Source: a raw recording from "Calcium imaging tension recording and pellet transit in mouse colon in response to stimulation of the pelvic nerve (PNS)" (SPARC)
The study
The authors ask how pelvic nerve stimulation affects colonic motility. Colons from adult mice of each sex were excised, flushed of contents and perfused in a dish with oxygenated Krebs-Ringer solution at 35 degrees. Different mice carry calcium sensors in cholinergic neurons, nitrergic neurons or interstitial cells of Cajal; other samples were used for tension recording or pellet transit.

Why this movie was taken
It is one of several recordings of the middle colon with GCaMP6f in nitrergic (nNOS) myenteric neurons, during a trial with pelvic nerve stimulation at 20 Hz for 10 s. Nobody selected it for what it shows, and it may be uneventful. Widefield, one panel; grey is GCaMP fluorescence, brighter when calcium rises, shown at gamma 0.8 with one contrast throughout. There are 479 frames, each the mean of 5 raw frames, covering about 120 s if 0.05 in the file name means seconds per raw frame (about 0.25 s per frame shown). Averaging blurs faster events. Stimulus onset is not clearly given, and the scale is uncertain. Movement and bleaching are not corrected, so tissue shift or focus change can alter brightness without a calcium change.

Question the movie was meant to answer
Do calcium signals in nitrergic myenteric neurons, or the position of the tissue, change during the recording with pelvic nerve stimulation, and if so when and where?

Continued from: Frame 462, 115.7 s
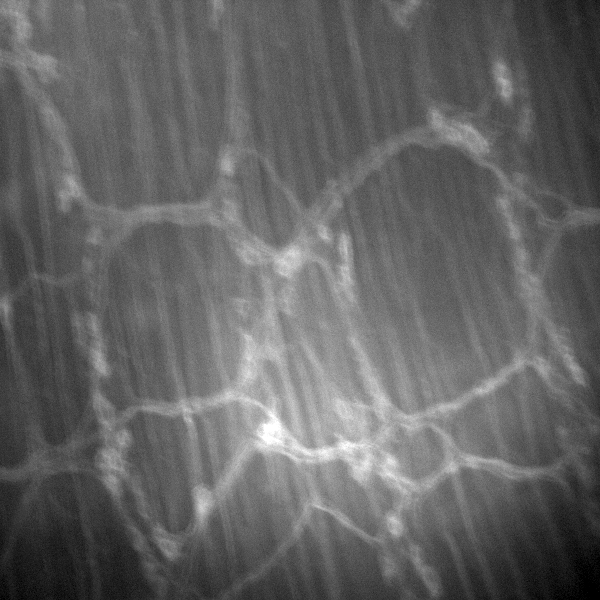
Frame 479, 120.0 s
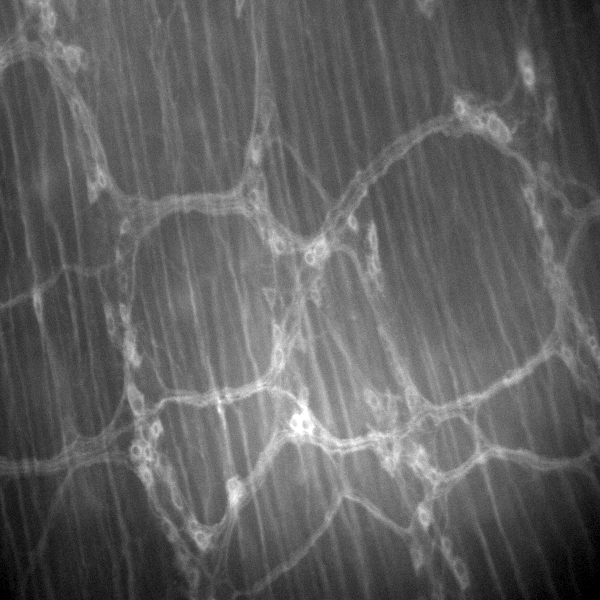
The colon wall reverses once more along the gut's long axis. It drifts slightly one way until 117.2 s, then goes back past its 115.7 s position, faster after 118.5 s and still moving when the recording ends. The ganglia finish roughly 1 to 2% closer along the long axis with little circular change, so this patch is again mostly carried by pull or recoil elsewhere, perhaps with slight longitudinal shortening.

Focus returns to the ganglia and nearby circular muscle axons by 117.2 s, softens, then sharpens again by 120.0 s, when rings of cytoplasmic sensor around the nuclei are clear across much of the patch. The bright cluster simply resolves into separate somata. The two somata that lit up at 38.7 s are inconspicuous again beside their brighter neighbours, and no neuron flares or dims independently of focus and position in this interval.

Over the whole recording, the patch underwent one strong circular contraction after the 43.7 s jerk and relaxed by about 82 to 92 s. A few nitrergic neurons brightened around its onset and at least two then faded. Weaker or briefer signals could be missed, and without a stimulus time neither the contraction nor these responses can be tied securely to pelvic nerve drive.

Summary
Nitrergic neurons in the myenteric plexus link a mesh of ganglia and probably send the fine parallel axons into the circular muscle. In the colon generally, their nitric oxide relaxes muscle, and pelvic nerve drive can reach the plexus through nicotinic synapses.

Until about 28 s the wall slid gently back and forth along the gut's long axis, carried almost as a unit, much as in spontaneous myogenic movement (PMC11937701). Circumferential pulses and shear came at 29 to 37 s. From 38.7 s two nitrergic somata lit up, and at 43.7 s the patch was thrown along both axes, moving farthest by about 47 s. The circular axis shortened by about 15 to 18% until 68 s while the long axis ended up to 17% longer, then both recovered, mostly by 82 to 92 s. This is a strong local circular contraction and relaxation. Small longitudinal slides continued to 120.0 s, when the ganglia lay close to their starting position. Focus alternated between axons and ganglia, through wall movement or refocusing.

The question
The movie answers this largely. Tissue position changes across the whole field: slight slides before 28 s, circumferential pulses from 29 s, the jerk at 43.7 s, a slow return until about 68 s, and the network intact and near its original place at 120.0 s.

Calcium changes in a few neurons. Two somata outside the main ganglia brighten at 38.7 s and are still bright at 43.4 s, nearly double their earlier level in the same place, while an adjacent ganglion does not. One soma in evenly lit tissue is bright from 40.9 to about 50 s, then fades by 59 s, and another in a ganglion chain loses more than half its contrast between 51 and 59 s. Most other brightness changes followed focus or the better-lit centre. The brightest cluster often reaches the top of the display range, so its steadiness is weak evidence. Stimulus onset is not recorded. Three sister nitrergic recordings under the same protocol make their first large, fast movement at about 36 to 41 s, which hints at a shared trigger, but a pelvic nerve effect is not proven here.

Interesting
1. Circular shortening of about 15 to 18% lasted from 44 to 70 s with lengthening along the gut. This fits a neurogenic contraction; in other work pelvic nerve stimulation evokes one in mouse colon (PMC11937701). Confidence is high that the patch contracted, low that the nerve caused it. A recorded stimulus marker with unstimulated and hexamethonium controls would test it.

2. Two somata brightened about 5 s before the jerk, and two others faded during the contraction. This could be nitrergic neurons switching on and off with the contraction, as described in PMC11937701. Confidence is high for the rise and moderate for the falls, because focus could contribute. A calcium-insensitive reference marker and stabilised imaging of the same cells over repeated trials would settle it.

3. Several nitrergic somata lie outside the main ganglia, singly or in small groups, including one on a thin strand (92.1 and 120.0 s) and the group containing the two that lit up at 38.7 s. Their location is fairly certain, but their role is not; they might be motor neurons or interneurons. Dye filling, marker staining and focal stimulation could identify their targets.

